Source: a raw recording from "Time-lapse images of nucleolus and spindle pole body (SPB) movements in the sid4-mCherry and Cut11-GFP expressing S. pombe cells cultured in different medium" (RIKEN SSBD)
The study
Live Schizosaccharomyces pombe were grown in five media (YEA with 3% glucose, YEA with 0.04% glucose, YEA with 3% glucose and NH4Cl, EMM, EMMG) and filmed to ask how nutrients affect movements in the nucleus. Each medium was imaged on a single day.

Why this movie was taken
It is one of several fields in YEA rich medium with 3% glucose, treated here as the reference. It was not chosen for any event and may be uneventful. Green is Cut11-GFP, nuclear envelope. Magenta, taken about 5 s after green, is a red marker of uncertain identity: listed as Sid4-mCherry (spindle pole body), but the dataset is named "nucleolus" and the body is about 1 µm wide, so it is probably nucleolar. Overlap is white; cell bodies are faint background. Single panel, 512 x 512 px, 0.16 µm per pixel; 61 frames, 30 s apart, 0 to 30 min. Twelve wholly black frames are missing files, not events. Each frame is a maximum projection of 41 planes 0.2 µm apart, lightly smoothed, with fixed contrast and no bleaching or drift correction, so depth is lost and envelopes may look like mottled discs. No stimulus is recorded; temperature and time in medium are unknown.

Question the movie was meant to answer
Do the nuclear envelope and the red-marked body change in shape or position over 30 min in this medium, and if so, how?

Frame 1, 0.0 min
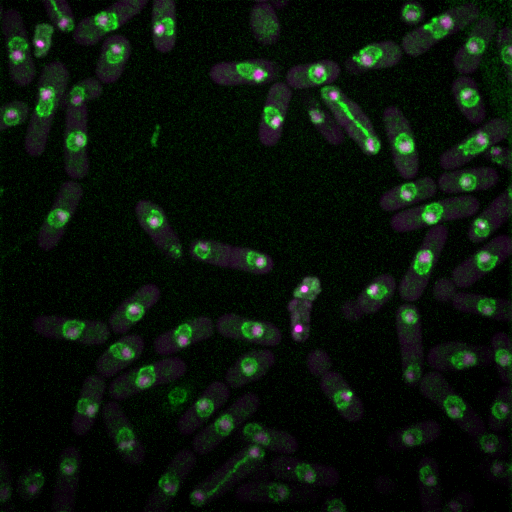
These are fission yeast nuclei, each bounded by an envelope that stays largely intact through the whole cell cycle, mitosis included. Cut11 is a transmembrane nucleoporin that sits in nuclear pores and, in mitosis, also helps anchor the spindle pole bodies in the envelope, so Cut11-GFP outlines the nucleus. In interphase, other work shows microtubules pushing on the nucleus to keep it near mid-cell, with the nucleolus usually opposite the spindle pole body. The movie asks how much envelope and red-marked body move and deform in glucose-rich medium.

The population is growing asynchronously. Most cells are probably in interphase, with one rounded or slightly lobed nucleus holding one broad red body, often off-centre. Two complete cells are in late anaphase: the spindle has driven their daughter nuclei about 10 µm apart, and a thin Cut11-lined bridge still joins them. A third bridge enters at the field edge. In the enlarged anaphase cell, both red bodies lie toward the bridge rather than at the leading tips where pole bodies belong, which favours a nucleolar identity. Other cells hold two separate nuclei, so they have probably finished nuclear division but not yet separated. A few small cells with diffuse Cut11 and compact, intense red bodies are probably unhealthy.

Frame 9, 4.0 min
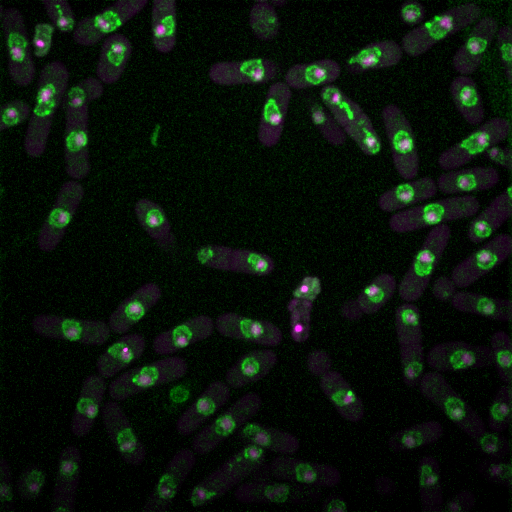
Both complete anaphase cells are ending nuclear division: they sever the Cut11-lined bridge, and their paired red bodies then draw slightly together, from 10.0 to 8.9 µm and from 11.3 to 10.6 µm, so spindle pushing has probably ended. In the cell beside the open area, the bridge thins near its middle by 0.5 min, gaps by about 1.5 min, and leaves two separated stubs, the longer one still near one daughter; a septum is visible between the daughters by about 3 min. The lower cell's bridge bows at 0.5-1 min, gaps near its middle at 1.5 min, and its stubs then shorten into beads. Other work shows that fission yeast dismantles pores and opens the envelope locally at the bridge midregion, which triggers spindle disassembly (PMC11148042), while the severed bridge stays sealed against leakage (PMC9018073). These gaps fit that, but show Cut11 loss, not membrane rupture directly. The remnants are probably absorbed into the daughters or dispersed.

Interphase nuclei mostly stay put but deform: one goes from pointed to rounder and back to angular, probably under microtubule forces. The dimming at two neighbouring cell ends may reflect tilting out of the imaged depth.

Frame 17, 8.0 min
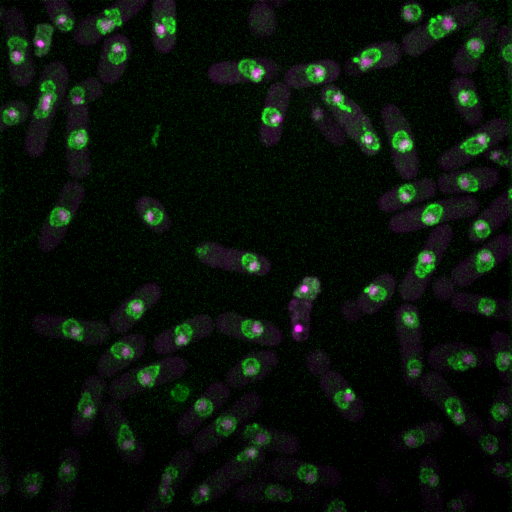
The late anaphase cells are clearing what is left of the bridge while several other nuclei begin to elongate, probably as spindles lengthen inside them. In the cell beside the open area, the longer Cut11 remnant shortens, bunches and by 8 min abuts its daughter nucleus, while the opposite stub shrinks to a small spot. This favours retraction into the daughter envelopes, although a projection cannot prove that the membranes are continuous. The paired red bodies keep closing, to about 8.2 µm there and 9.8 µm in the lower cell, as expected once a spindle no longer pushes them apart; each stays on the former bridge side. The lower cell's beads have almost gone.

In a left-hand cell and an upper-left cell, ruffled nuclei lengthen and the single red body draws out along the cell axis by about 7-8 min; near the lower edge another nucleus reaches about 6 µm. All three are probably in early anaphase.

A cell already divided by a septum kinks at its division site between 7.5 and 8 min, probably as its daughters start to separate. Other nuclei change shape in place: a pear-shaped one near the severed-bridge cell rounds up by 6.5 min.

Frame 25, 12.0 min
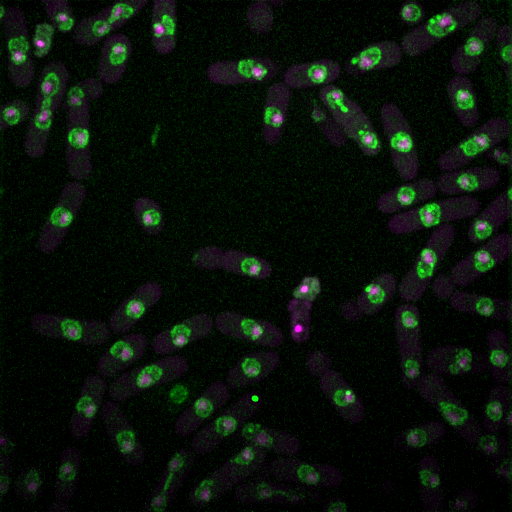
Several more nuclei are dividing by closed mitosis: the spindle, which is unlabelled, is probably elongating inside each envelope and pulling it into a dumbbell. The lower-edge nucleus flagged at 8 min is now clearly in anaphase: it pinches into a dumbbell by 8.5-9 min, and at 12 min its two lobes lie about 7 µm apart, joined by a thin Cut11-lined bridge. In the left-hand cell, the elongated nucleus becomes two lobes about 6 µm apart with a thicker neck. The upper-left nucleus and a second nucleus near the lower edge are also two linked lobes by 11 min; the second one's far lobe then fades, probably by leaving the imaged depth, so only its thin bridge stays clear. The lost frames hide when these last three necks formed.

In the left-hand cell, the red body, a bar at 8.5 min, is two bodies by 11-11.5 min, one per lobe and both toward the neck. Such stretching fits late-segregating nucleolar material better than pole bodies.

The severed-bridge cell still keeps Cut11 beads beside both daughters, so clearance is slow. Most interphase nuclei only deform slightly.

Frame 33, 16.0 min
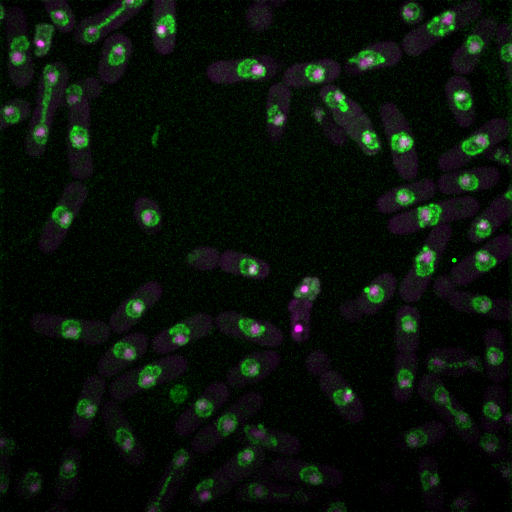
The mitoses are now in spindle elongation (anaphase B): sliding of the unlabelled spindle microtubules probably drives the lobes apart while the envelope is drawn into thin bridges. In the left-hand cell the lobes separate from about 6 to 10 µm, and in the upper-left cell from about 4 to at least 8 µm, as its far lobe leaves the field. Both average about 1 µm/min, near anaphase B speeds reported in other work, and Cut11 remains along both bridges.

Two more nuclei near the right edge begin dividing. One stretches at 12.5 min, forms a dumbbell by 13.5-14 min and reaches about 6 µm. The other elongates later and keeps a shorter, thicker neck. Each separated lobe carries a red body.

The lower-edge cell is further along, its bridge fading near both daughters. The severed-bridge cell has mostly cleared Cut11 beads beside one daughter but keeps them beside the other, so clearance is uneven.

In a right-hand cell that already held two nuclei, the daughters move apart at the septum between 13.5 and 14 min and a cleft opens, so cell separation is abrupt. Other undivided nuclei stay near their positions, a few becoming more ruffled.

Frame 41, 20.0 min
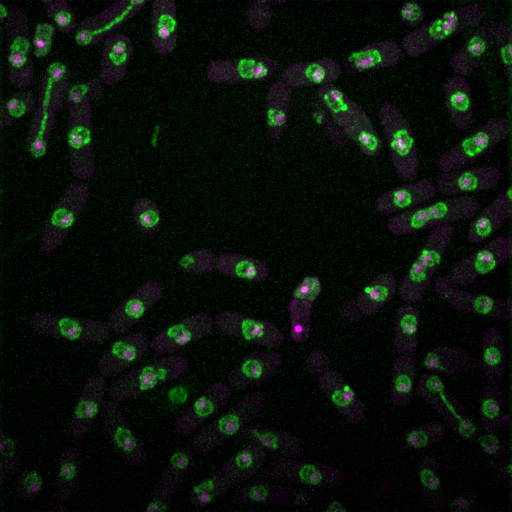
A second group of nuclei is entering anaphase while the earlier one finishes. In two neighbouring cells on the right, the unlabelled spindle is probably stretching each nucleus from within: ruffled envelopes elongate mainly after 18 min, one into a smooth dumbbell about 6 µm long, the other into a bent, lobed shape. In each, the red body draws out into a bar along the division axis, further support for nucleolar material. Both were ruffled beforehand, perhaps from extra envelope or early spindle forces, but other ruffled nuclei have not divided. A lower-left nucleus gains a side lobe, possibly another early division.

Anaphase B continues in the left-hand cell, whose lobes separate from about 10 to nearly 13 µm, levelling off by 19.5 min, and in a right-hand cell, from about 5.5 to 8.5 µm as its neck thins. The upper-left bridge now bows, perhaps as its spindle bends under load; other work sees long fission yeast spindles buckle more beyond about 9 µm (PMC4290452).

The lower-edge bridge beads at 17 min and is gone by 18.5 min, while its daughters keep their spacing, so breakdown again follows the end of separation. The other right-edge bridge loses Cut11 from its far end and shortens toward the daughter still in depth by 20 min.

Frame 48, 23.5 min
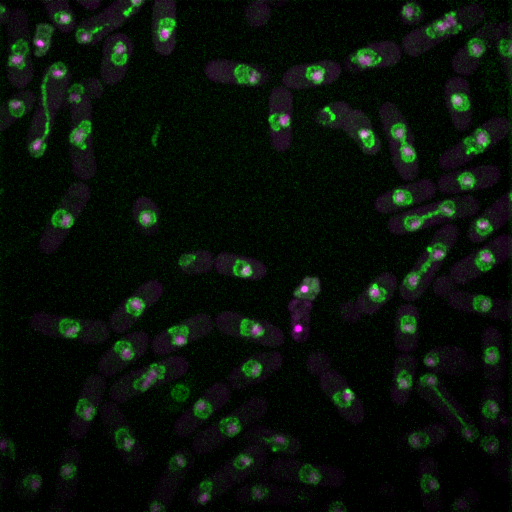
The population continues through staggered closed mitoses, and another cell now appears to be separating: the severed-bridge cell, about 20 min after its bridge broke. Between 21.5 and 22.5 min its straight outline bends sharply at the septum as one daughter swings aside, probably as septum digestion turns the old junction into a hinge. That daughter's envelope and red body dim, perhaps by tilting out of depth, but its bright Cut11 remnants persist.

In the two neighbouring right-hand cells, the lobes part from about 3 to 6 µm as their necks become bridges and each red bar resolves into two bodies. A nearby ruffled nucleus becomes a dumbbell by 22.5 min, and the lower-left lobed one now holds a red bar, supporting division. Ruffling therefore often precedes anaphase, perhaps as spare envelope.

The left-hand daughters hold at nearly 13 µm while their bridge bows, suggesting separation has stalled. The upper-left bridge beads and breaks by 23-23.5 min, so bowing preceded breakdown there.

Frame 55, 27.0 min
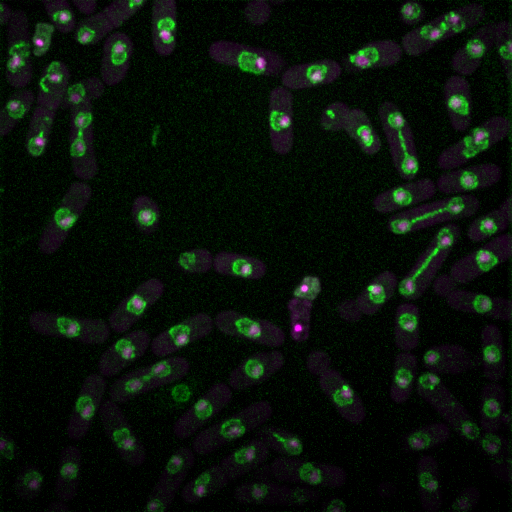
Three neighbouring right-hand cells are in anaphase B together: their unlabelled spindles probably push the lobes from about 4-6 to 7.5-10 µm apart, again near 1 µm/min, while Cut11-lined bridges lengthen and thin. In one, a bright envelope bleb beside a lobe disappears and the rough neck smooths as the bridge extends, as expected if spare envelope supplies elongation, though pore protein alone could redistribute.

Three more nuclei split. In the lower-left and top-right cells, red bars resolve into paired bodies, one per lobe; a ruffled left-hand nucleus stretches by 25 min and by 27 min is a dumbbell with lobes about 4.5 µm apart.

Meanwhile, the left-hand cell's bowed bridge breaks between 24 and 25 min, its upper remnant curling beside that daughter, consistent with lost tension, and a septum shows at mid-cell. The thin lower-right bridge gaps by 24 min without bowing and is nearly gone by 26 min. The upper-left remnants near the visible daughter clear by 25 min, far faster than in the hinged cell, so clearance time varies.

The lower cell whose bridge broke at 1.5 min separates abruptly at 25-25.5 min.

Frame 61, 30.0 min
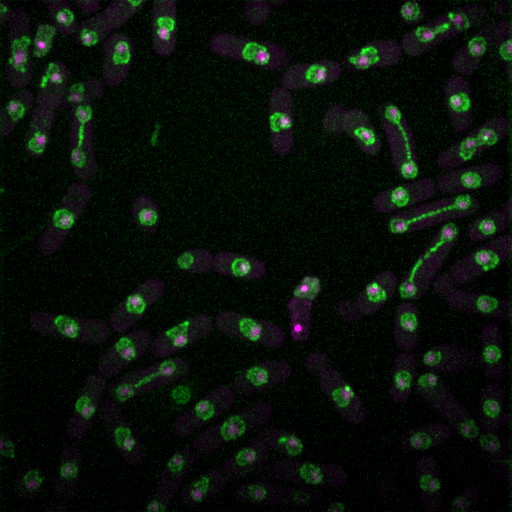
The staggered divisions continue to the end, and the most advanced spindles are probably slowing. In the three right-hand anaphase cells the lobes part by only about 1.7 µm, to roughly 9-11 µm, near 0.6 µm/min. The newer lower-left and left-hand pairs separate faster, reaching about 8 and 7 µm. The lowest of the three bridges, straight until 29 min, bows by about 1 µm and beads by 30 min, as some but not all earlier bridges did before breaking; the uppermost curves more gently. A ruffled right-hand nucleus becomes two lobes about 3.5 µm apart, each with a red body.

The broken left-hand bridge shortens beside both daughters, whose red bodies have drawn back from 12 µm before the break to about 10 µm, so a bridge or spindle no longer holds them apart. A thin tail on a lower-edge nucleus shrinks to a stub after 28 min, consistent with envelope retraction. The hinged daughter's remnants fade abruptly at 27-27.5 min with its nucleus already faint, so tilting out of depth is likelier than clearance.

Undivided nuclei mostly deform in place, their red bodies typically ending within 1 µm of where they began: over 30 min in this medium, mitosis drives the largest envelope and red-body movements.

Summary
Fission yeast divides its nucleus by closed mitosis: a spindle inside the envelope, unlabelled here, probably pushes the nucleus into two lobes. Cut11-GFP follows the pore-bearing envelope. At 0 min the population is asynchronous, mostly interphase, with two complete cells in late anaphase. Their bridges lose Cut11 from about 0.5-1.5 min, and the remnants shorten or disperse. About a dozen more nuclei divide in staggered fashion: several from about 5-16 min, three neighbouring right-hand cells mainly from 18-30 min, and others up to the end. Lobes part at about 1 µm/min, slowing near 9-13 µm, while red bodies stretch and split between them. Several bridges then bead or gap and break, at 17-18.5 and 23-25 min, some after bowing. Other work attributes this step to local pore disassembly at the bridge midregion (PMC11148042), with each daughter staying sealed (PMC9018073). Paired red bodies then draw back together by about 0.5-2 µm. Four cells part abruptly at their division sites (7.5-8, 13.5-14, 21.5-22.5 and 25-25.5 min); the last two do so 20-24 min after their bridges broke. Undivided nuclei mostly deform in place.

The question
Yes, both structures change, and mitosis causes the largest changes. Dividing envelopes go from rounded or ruffled to dumbbells, then to two nuclei about 9-13 µm apart (left-hand cell, 6-25 min; right-hand cells, 18-30 min). The red body usually stretches into a bar, then becomes one body per lobe (7-11.5 and 19-23.5 min), which fits nucleolar material better than a pole body. Undivided nuclei round up or ruffle but mostly stay put: their red body, often at the margin, ends a median of about 0.8 µm from its start. The movie answers this partly: clear for mitosis, weak for small interphase motion, given projection, uncorrected drift and missing frames. It cannot show nutrient dependence.

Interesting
1. Several envelopes ruffled before anaphase, and one bleb vanished as its bridge lengthened. Membrane stored beforehand could supply division. Confidence is low to moderate, because some ruffled nuclei never divided and Cut11 reports pores rather than membrane. Test: measure envelope area in 3D with a membrane marker and a spindle marker.

2. Bridges bowed before breaking in the lower, upper-left and left-hand cells, and a right-hand bridge bowed at 30 min, but the severed-bridge, lower-edge and lower-right bridges broke while nearly straight. The spindle may keep pushing after the daughters reach the cell ends, or the bridge may lose tension; either way, bowing is not required for breakage. The sequence is moderately sure and the cause is not. Test: film tubulin with Cut11, cut spindles by laser, and compare cells of different length.

3. Cut11 remnants cleared within about 2 min beside one upper-left daughter, but lasted over 20 min in the hinged cell. Pore reabsorption or envelope resealing may vary. The persistence is fairly sure, but its end is obscured by probable tilting. Test: image a membrane marker, a nuclear leakage reporter and ESCRT (membrane-sealing) mutants.

